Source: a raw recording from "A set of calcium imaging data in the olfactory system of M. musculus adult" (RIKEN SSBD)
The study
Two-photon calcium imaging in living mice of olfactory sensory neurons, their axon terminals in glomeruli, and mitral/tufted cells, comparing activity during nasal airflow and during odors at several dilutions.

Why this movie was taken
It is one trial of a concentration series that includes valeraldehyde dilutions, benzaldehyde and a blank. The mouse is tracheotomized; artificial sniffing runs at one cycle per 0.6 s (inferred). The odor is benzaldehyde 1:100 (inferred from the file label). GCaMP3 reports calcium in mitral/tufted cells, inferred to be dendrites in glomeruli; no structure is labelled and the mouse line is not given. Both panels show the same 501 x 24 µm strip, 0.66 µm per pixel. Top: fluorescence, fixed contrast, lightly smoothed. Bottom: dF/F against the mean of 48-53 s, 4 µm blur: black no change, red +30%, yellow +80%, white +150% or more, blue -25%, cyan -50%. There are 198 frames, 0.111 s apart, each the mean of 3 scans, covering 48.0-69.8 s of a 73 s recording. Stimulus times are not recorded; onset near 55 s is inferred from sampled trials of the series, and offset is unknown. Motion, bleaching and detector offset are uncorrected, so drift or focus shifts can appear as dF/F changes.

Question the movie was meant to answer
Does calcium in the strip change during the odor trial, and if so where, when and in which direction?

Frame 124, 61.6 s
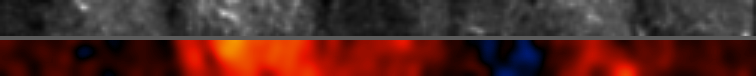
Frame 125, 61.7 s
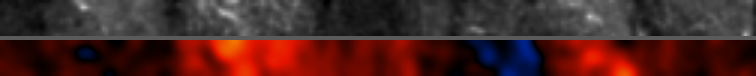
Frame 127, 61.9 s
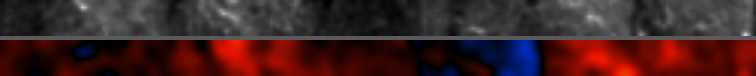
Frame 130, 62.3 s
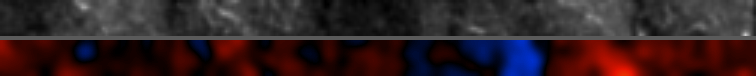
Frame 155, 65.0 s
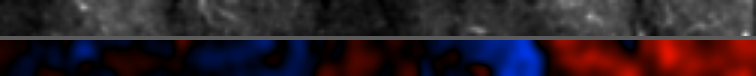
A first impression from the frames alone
The most airflow-driven glomerulus goes silent to airflow for about 8 s after a strong odor response. Seen: before odor this patch pulsed about 9% on each sniff. After its odor pulses shrank, the core fell to about 15-20% below baseline, lost the rhythm (under about 1%) and stayed so to the last frame, while the far outer tissue kept pulsing. Known: airflow can drive olfactory sensory neurons, partly by mechanosensation. Inference: odor adaptation in the sensory neurons may also remove the airflow response, because both signals share transduction. Lasting presynaptic or periglomerular inhibition is the alternative. The low mean could then reveal how much resting dendritic calcium depends on airflow. The background does not predict a glomerulus-specific loss of airflow drive outlasting the odor.

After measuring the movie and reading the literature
Strong odor temporarily silences one glomerulus's airflow rhythm
In one mouse, one patch of the smell-processing brain that normally flickered with each artificial sniff dimmed and lost most of its flicker after two of the three odor trials that excited it or might have done so, the strongest doses, for at least 8 seconds in one trial and with gradual recovery in the other; why is not known.

What is missing comes first. Sensory axons were not imaged, inhibition was not blocked, and the no-odor rhythm was not proved mechanical. There is one mouse, one patch and one trial per condition. The cause is therefore untested.

Before odor, patch D, probably one glomerulus (inferred), brightens with every 0.6 s artificial sniff by 9.6% of its fluorescence. The rhythm runs unchanged through the blank. Benzaldehyde 1:100 excites D strongly; the response fades during the odor. Afterward the core sits about a third below baseline, under its usual sniff trough, and the patch rhythm is 0.4-0.5%, at the noise level, to the end of the excerpt. A tiny core residual of about 1% may remain. An injected rhythm is recovered, no shifted frequency replaces it, and 14 of 15 tiles of D lose it. Averaging three scans per frame did not create this: C and F pulse in the same frames.

D lost over half its rhythm in 2 of 4 odor trials. After valeraldehyde 1:100 it falls to 0.24 of normal, then rises to 0.66 as the mean recovers. After 1:300 it is 0.93, after 1:2700 1.05, and in the blank 1.07. Within D the loss therefore ranks with its own odor response.

Across patches that rule fails. Of 7 strongly driven, rhythmic patch-trials, 3 lose over half and 4 gain; only D after benzaldehyde stays silent. C, driven more strongly by benzaldehyde, loses rhythm briefly and recovers. F gains rhythm, possibly from lingering odor. The first reader's statement that outer tissue kept pulsing is wrong: F began to pulse.

A small focus change exists. Neighbors in the same scan lines keep their structure, so it is unlikely to remove a rhythm from all of D, but it may add to the fall in mean.

I lean toward desensitized receptor neurons (about 45%): dose ranking, fading in benzaldehyde, and no strongly active strip neighbor left to inhibit D. Against it, D's response to valeraldehyde 1:100 fades less and keeps pulsing during odor, yet rhythm is lost afterward. Inhibition inside D's glomerulus (33%) and reduced mitral/tufted excitability or indicator nonlinearity (17%) remain open.

The nearest opened paper, PMC4585128, shows peripheral habituation of odor responses in the same cell class. Airflow-dependent resting glomerular calcium is also known (PMC13116878). What remains new is their apparent meeting: a no-odor sniff rhythm and resting level lost after strong odor, in one patch. Iwata 2017, the likely source, was not readable and may show it.

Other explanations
1. Circuit inhibition inside D's own glomerulus (presynaptic GABA-B, periglomerular), about 33%. For: specific to D, outlasts odor, mean below the sniff trough; in Var100 the rhythm is strong through most of the odor and lost near its end. Against, only weakly: the mild suppression in Var2700 lowers D's mean by 10-14% while pulses stay at 10-14% of F; this concerns lateral, weak inhibition. Not excluded.

2. Reduced mitral/tufted excitability (after-hyperpolarization), or calcium so low that GCaMP3 under-reports small pulses, about 17%. For: calcium under the usual trough; GCaMP3 is nonlinear (established knowledge). Against, weakly: in Bz the amplitude divided by local mean falls more than tenfold while the inner half dims only about 10%. Not excluded.

3. Focus or position change as main cause, about 4%. For: D's structure changes most (r 0.4-0.6), a spot brightens at x 475. Against: neighbors in the same lines keep r 0.87-0.96; in Var100 the uncorrected match in D worsens (0.80 -> 0.72) while rhythm recovers, though with a 2-px shift allowed the match improves (0.80 -> 0.88), so this point is weaker than it looks. The rhythm is lost in 14 of 15 tiles. Focus may add to the mean drop.

4. Sniffing stopped or changed frequency, under 1%: C pulses at 1.70 Hz and F at 1.68 Hz after Bz.

5. Bleaching or laser drift, under 1%: neighbors unchanged or brighter; Var100 recovers.

6. The rhythm is trace odor and not airflow: untested. It would make this ordinary odor adaptation. The rhythm is unchanged through the blank, but the blank also raises F by 23%, so some odor contamination of the line is possible.

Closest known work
Nearest opened: PMC4585128 (passages). Same: mitral/tufted glomerular GCaMP responses fall after a long odor, assigned to receptor-neuron adaptation because nerve-stimulated responses were spared; cross-habituation to a similar odor. Differs: tests odor responses, not the no-odor sniff rhythm or resting level; 30-s odor, recovery by 6 min. Left as new: loss of the no-odor sniff rhythm together with a drop in resting calcium, in one patch of one mouse.

PMC13116878 (passages): resting glomerular calcium depends partly on nasal airflow and differs among glomeruli; plugging a nostril lowers it; summarizes Iwata 2017. No sniff-by-sniff loss after strong odor in the passages read.

PMC7378796 (passages): sniff locking without odor, partly mechanosensory. No post-odor silencing in the passages read.

PMC11908152 (passages): concentration-dependent and suppressed mitral/tufted glomeruli, including benzaldehyde, during odor; says the non-monotonic decrease is not rapid adaptation.

PMC4672005 (passages): adaptation lowers effective odor concentration in mitral/tufted spiking during odor.

Not opened, leads only: PMC6666444 (Lecoq 2009, peripheral adaptation at high concentration) and PMC4299258 (Connelly 2015, odorant receptors underlie mechanosensitivity); both unavailable.

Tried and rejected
- Focus or motion as sole cause: unlikely from neighbors and 14 of 15 tiles; contribution to the mean drop not excluded.
- Detection failure or frequency shift: rejected by injected sine and full-band search.
- Dimming alone: rejected by local-mean normalization.
- Spontaneous waning: rejected by blank and Var2700.
- Sniffing halted: rejected by C and F.
- Ongoing lateral inhibition from strip neighbors: unlikely, F at +201% in Var300 with D intact; glomeruli outside the strip unseen.
- 'Strong response predicts loss' as a general rule: rejected, 3 of 7.
- 'Response must fade during odor': weakened by Var100.
- Source and two key references: not available.

